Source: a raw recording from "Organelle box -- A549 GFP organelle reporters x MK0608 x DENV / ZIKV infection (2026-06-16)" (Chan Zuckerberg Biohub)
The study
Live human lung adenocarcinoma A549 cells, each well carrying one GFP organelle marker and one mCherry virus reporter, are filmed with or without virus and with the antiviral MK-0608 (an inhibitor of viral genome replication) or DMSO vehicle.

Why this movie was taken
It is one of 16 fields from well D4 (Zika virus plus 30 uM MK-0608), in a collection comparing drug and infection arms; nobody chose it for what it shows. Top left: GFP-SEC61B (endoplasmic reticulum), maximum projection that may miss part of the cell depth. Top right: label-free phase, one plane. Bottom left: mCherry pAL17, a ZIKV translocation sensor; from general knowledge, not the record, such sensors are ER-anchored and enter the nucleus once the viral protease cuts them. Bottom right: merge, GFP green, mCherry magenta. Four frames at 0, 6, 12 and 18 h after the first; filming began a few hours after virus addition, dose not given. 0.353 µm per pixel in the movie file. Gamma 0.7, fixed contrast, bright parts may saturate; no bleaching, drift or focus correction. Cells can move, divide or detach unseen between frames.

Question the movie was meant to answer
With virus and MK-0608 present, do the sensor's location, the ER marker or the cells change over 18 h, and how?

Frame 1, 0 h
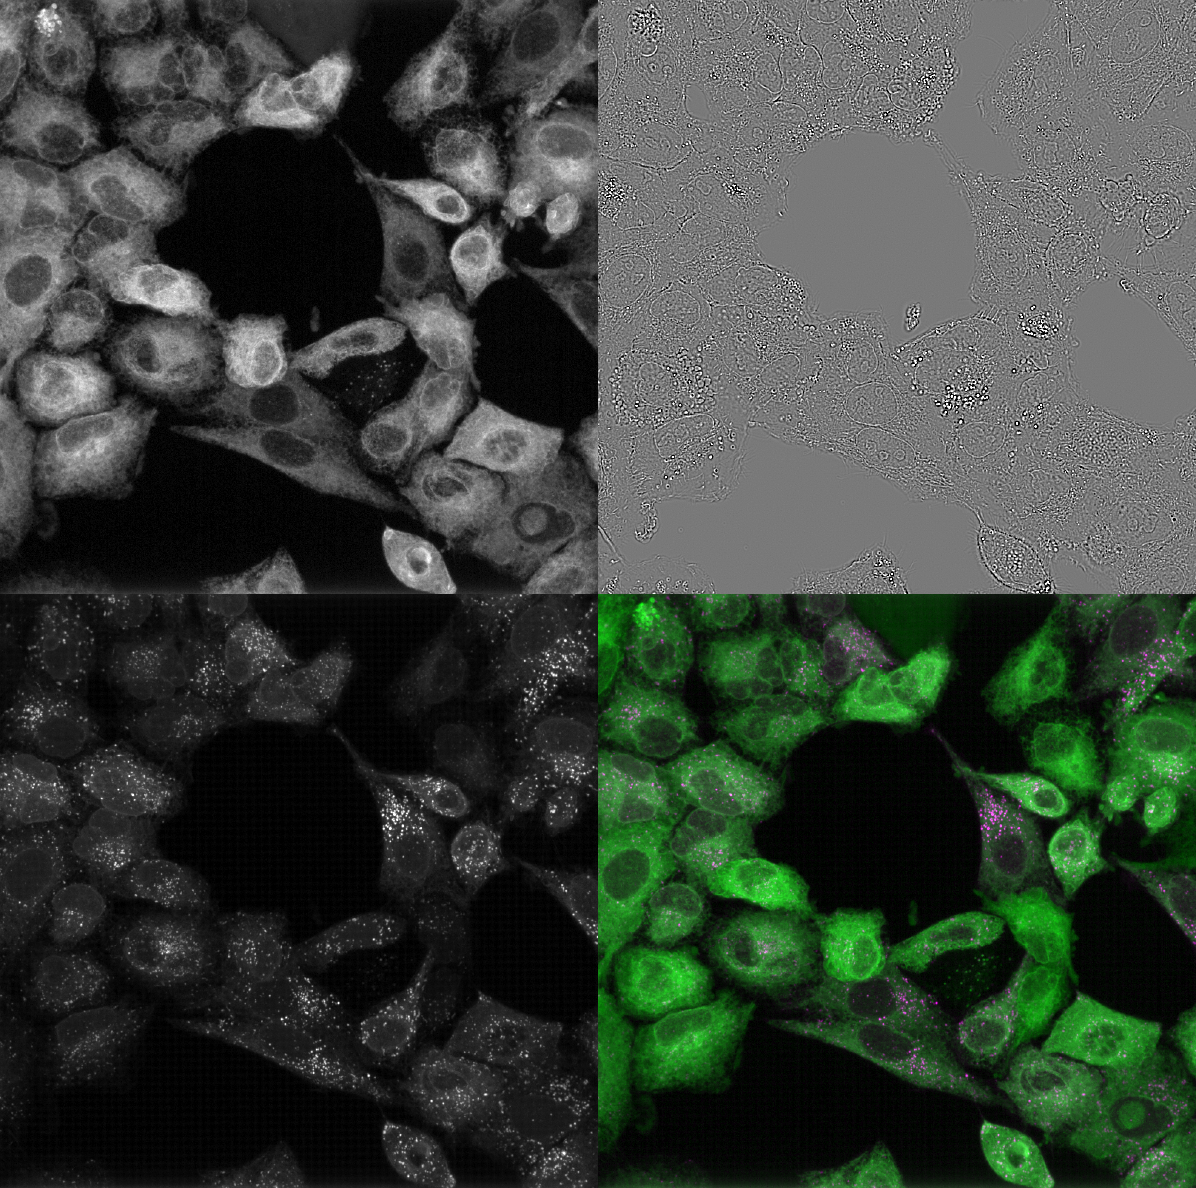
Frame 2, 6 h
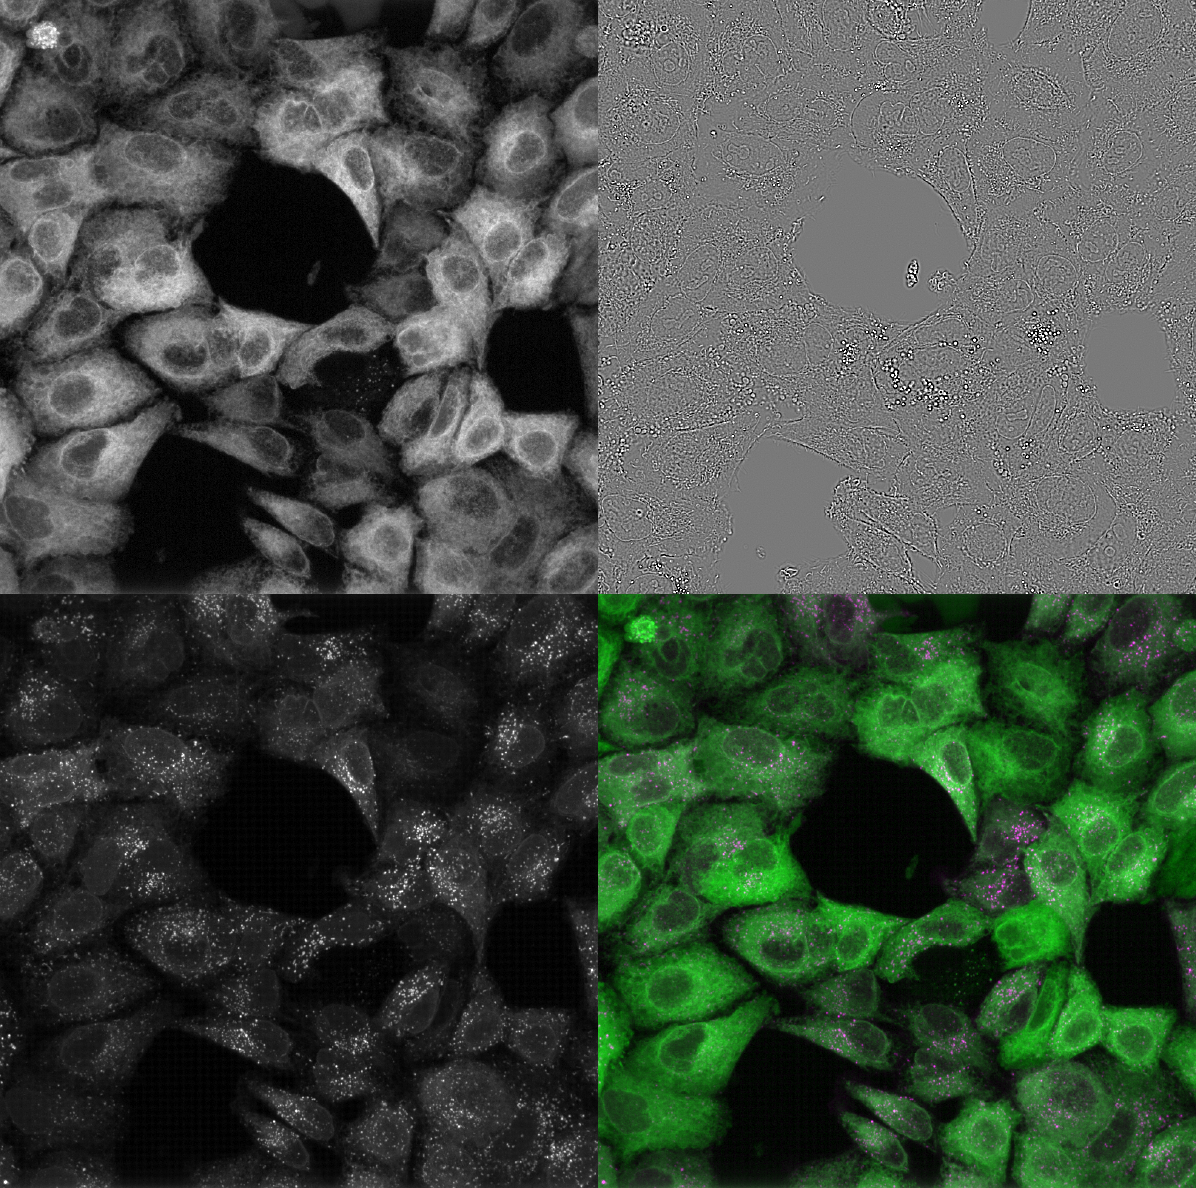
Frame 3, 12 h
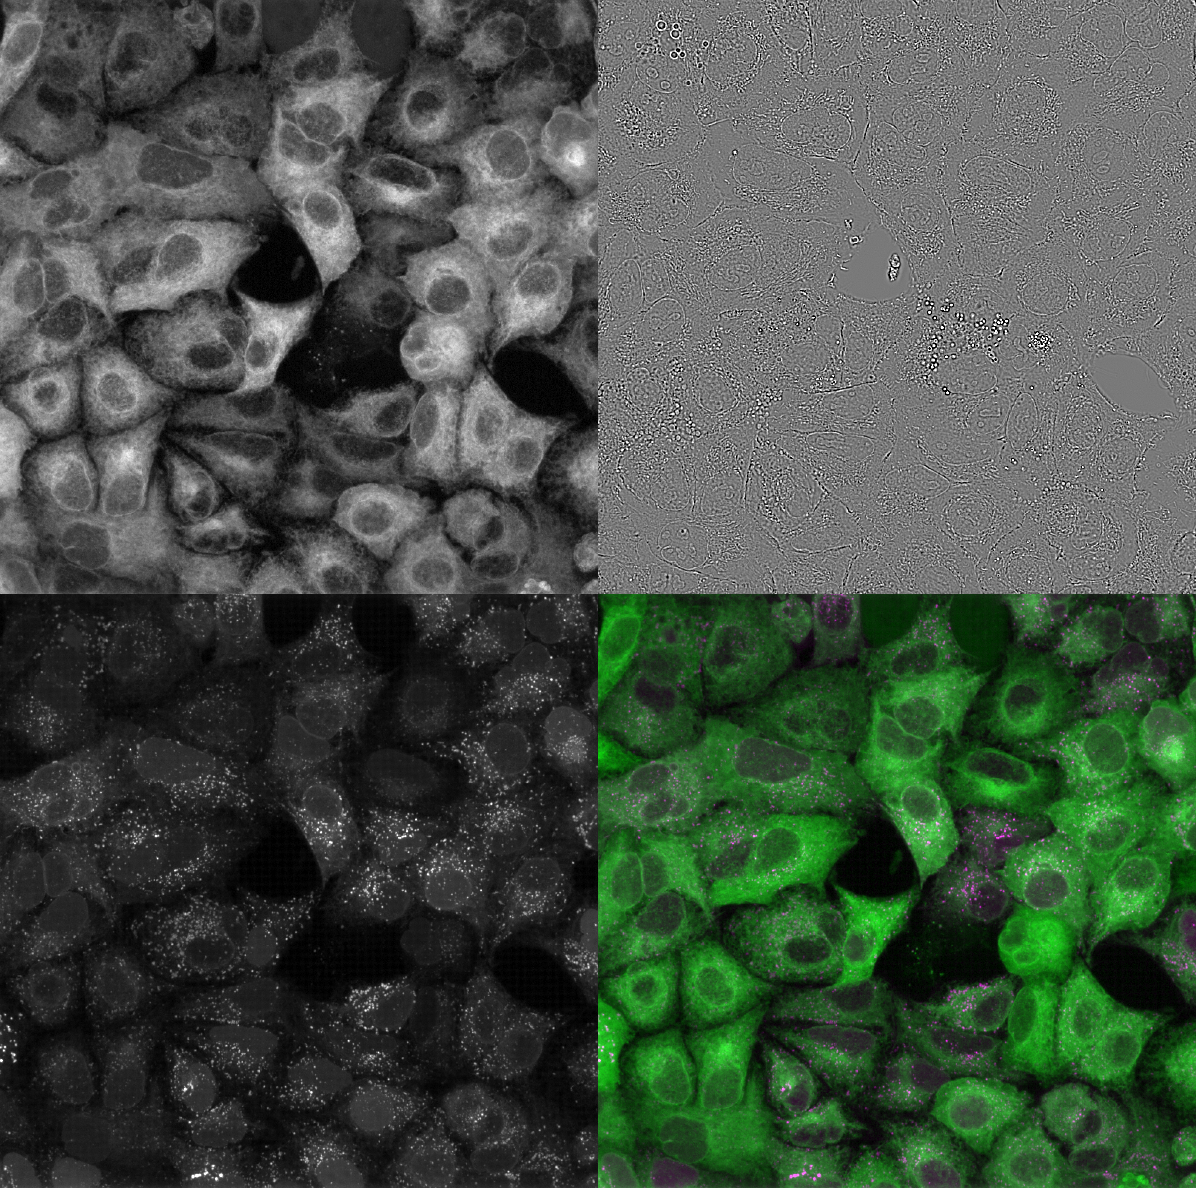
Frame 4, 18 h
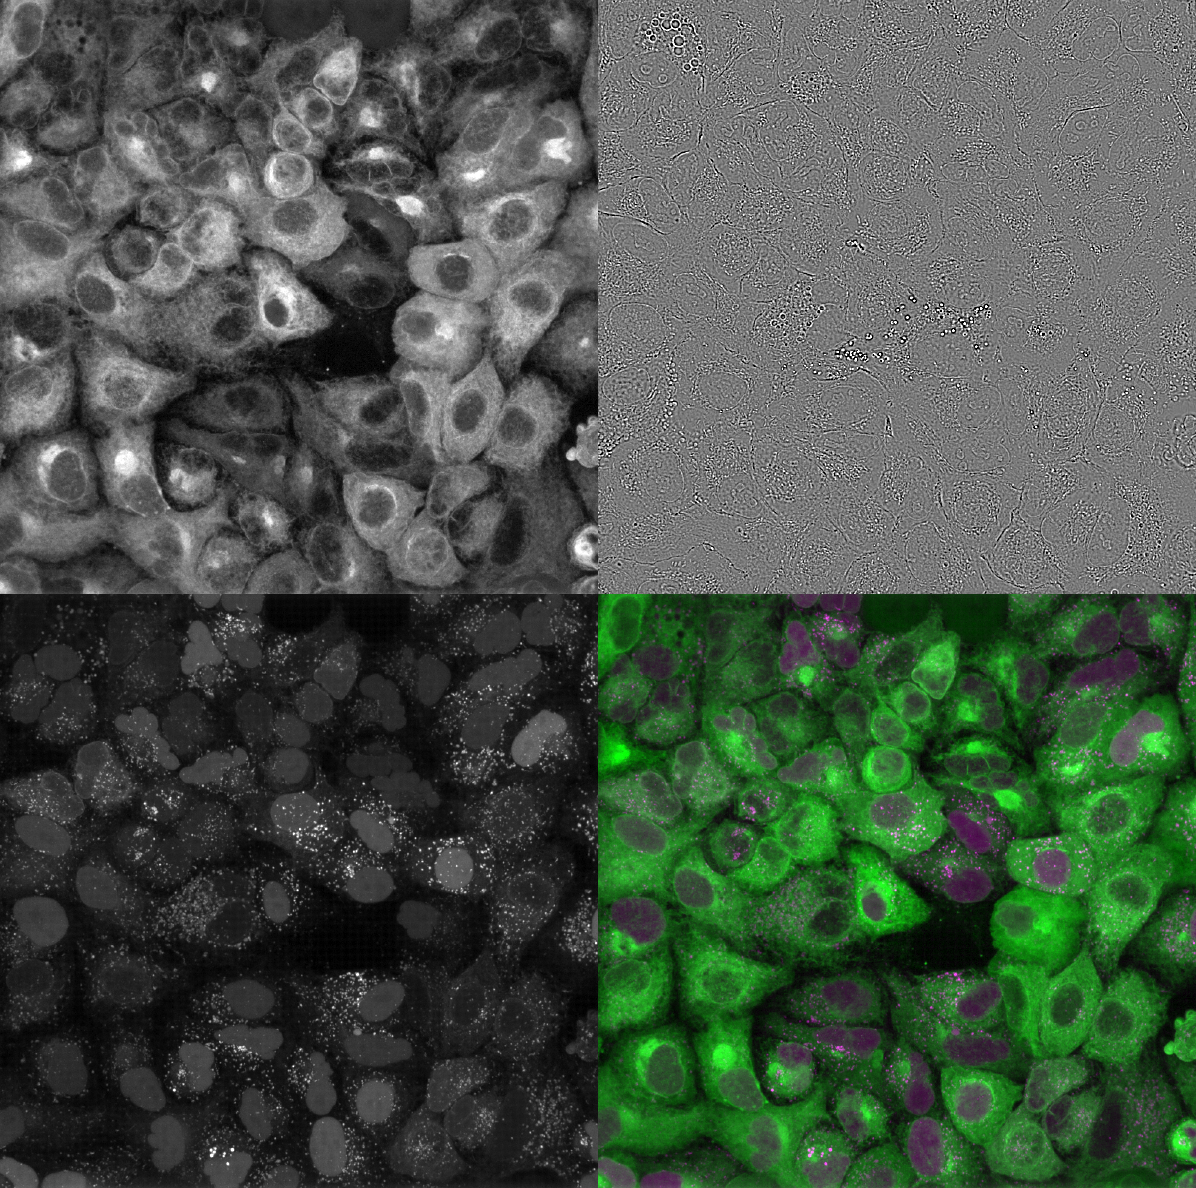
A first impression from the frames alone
Sensor response breaks through MK-0608 late, in many cells within one six-hour interval. Only a handful of nuclei exceed their cytoplasm in sensor signal at 12 h, but roughly thirty do at 18 h, alongside compact ER masses. The earlier field comparison gives vehicle-like counts of positive nuclei by 18 h but weaker filling per nucleus (about three-fold over cytoplasm against six- to eight-fold). The drug therefore seems to change the timing and strength in each cell more than the number of cells that respond. Possible causes are slow drug activation, drug depletion, residual replication slowly reaching a protease threshold, or a lower effective virus dose in this well. Selection of a resistant virus is unlikely in this time across so many cells.

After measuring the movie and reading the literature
MK-0608 well shows later Zika sensor response
In one Zika-exposed well given the antiviral MK-0608, the infection sensor filled 2 of 87 marked nuclei at 12 hours and 45 of 109 at 18 hours, about what an infected well without the drug showed roughly one six-hour frame earlier; whether the drug caused the lag is untested.

What cannot be tested comes first: each arm is one well, dose and drug timing are not recorded, and there is no uncleavable sensor. The cause of the difference is therefore open.

What is seen is clear. The sensor is expected to sit on the ER until the Zika protease frees it to enter the nucleus. In the main MK-0608 field 1 of 50 marked nuclei exceeded cytoplasm 1.5-fold at 12 h and 28 of 65 at 18 h; the second field of the well went from 1 of 37 to 17 of 44. Four definitions of cytoplasm keep the jump. A segmentation-free correlation of sensor with ER marker fell from 0.69 to 0.41, and compact ER masses rose from 21 to 38. Uninfected fields stayed nearly blank at 18 h, with drug (0 of 29) or without (2 of 31). Fixed contrast and nearly flat mean signal argue against a display artefact; projection may alter absolute ratios, but equally in all arms.

The reader's interpretation is half right. Timing differs: vehicle fields had 3 of 77, 50 of 102 and 81 of 109 positive at 6, 12 and 18 h. But the number of responding cells is also lower with drug at 18 h, 45 of 109 against 81 of 109, so 'strength more than number' is not supported. Weaker filling is mostly what vehicle shows one frame earlier, and vehicle makes the same abrupt jump, between 6 and 12 h.

The lag is about 7 h by counts (intervals within 4.4-8.9 h) but only 1.9-5.5 h by correlation. Other measurements also strain a pure shift: positive nuclei in D4_2 are dimmer than vehicle's at 12 h (133 against 181-183), and ER-mass area is about half. 'Several hours later, broadly similar course' is as far as the data go.

Partial inhibition slowing viral protein build-up to the sensor threshold is the simplest account. It fits the nearest paper: 7DMA, the same compound, has a Zika EC50 described as comparable to 5-15 uM, and Zika RNA production begins around 10-12 h in Vero cells. A similar reporter shows progressive translocation in dengue infection, and perinuclear ER convergence in Zika infection is known. What remains new is the single-cell timing under this drug. A lower virus dose in this well would look the same; slow activation or depletion of drug cannot be separated at 6 h sampling. Replicate wells at measured, matched dose, imaged every 30 min, with a drug dose series, would decide.

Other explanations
1. Lower effective virus dose, later entry or other well difference in D4: predicts the same lag. For: one well per arm, dose unrecorded. Against: nothing decisive. About 0.25. Not testable here.
2. Slow drug activation or depletion as the timing mechanism (a sub-case of a drug effect): For: most of the rise follows 12 h. Against: the rise is no steeper than vehicle's 6-12 h rise. About 0.15; not separable from steady partial inhibition at 6 h sampling.
3. Second-round infection adds late positives: against, 2/87 to 45/109 in one interval across both fields. About 0.05; not tested directly.
4. Toxicity or crowding moves sensor into nuclei: against, drug without virus 0/29 in a crowded field, DMSO without virus 2/31. About 0.02.
5. Display, projection, focus or segmentation artefact: about 0.03. Contrast and layout are fixed across arms, three measurements agree, uninfected fields lack it. A projection can shift absolute N/C and ER-mass brightness in every arm, so fold values are relative.
6. Resistant virus: <0.01, established knowledge on time and cell number.

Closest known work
Nearest, PMC4862633 (opened, passages): 7DMA, the same compound as MK-0608, inhibits ZIKV in Vero cells; viral RNA production starts at 10-12 h; addition can wait to about 10 h before potency is lost; ZIKV EC50 is called comparable to the 5-15 uM for other flaviviruses. Same drug and virus; bulk endpoints, other cells. Left as new: single-cell sensor timing under this drug.
PMC9640912 (opened, passages): ER-anchored, NLS-bearing, protease-released reporter with ER marker; DENV translocation from about 8 h, half-maximum near 14 h, none in mock. Same readout; DENV, U2OS, no antiviral in the passages read.
PMC10754076 (opened, passages): ZIKV ER clusters converge into perinuclear replication compartments; bortezomib or a FASN inhibitor disrupts them. Same ER masses; no polymerase inhibitor in the passages read.
PMC9382109 (opened, passages): HCV antivirals lose efficacy when added during ongoing infection. Related principle, another virus.
PMC13711039 (abstract opening only): antiviral readouts depend on kinetics and assay. Conceptual match.

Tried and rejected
First threshold-tree segmentation: 23-56 'positives' even in uninfected fields, because it outlined puncta and whole cells; discarded. Second automatic segmentation: missed most nuclei early; support only. Hand-placed nuclei were unblinded and some lobes may count twice; bright nuclei are easier to see, which can inflate fractions in infected arms. The D4 12 h versus uninfected 18 h median N/C difference (p=0.0008) was not used as proof of early onset: density differs and thresholded counts do not differ. The 'lag at 12 h' in a check is censored at 6 h, because vehicle at 0 h was not hand-marked, and is not used. A folder of an unopened movie was present in the sandbox; it was not measured.

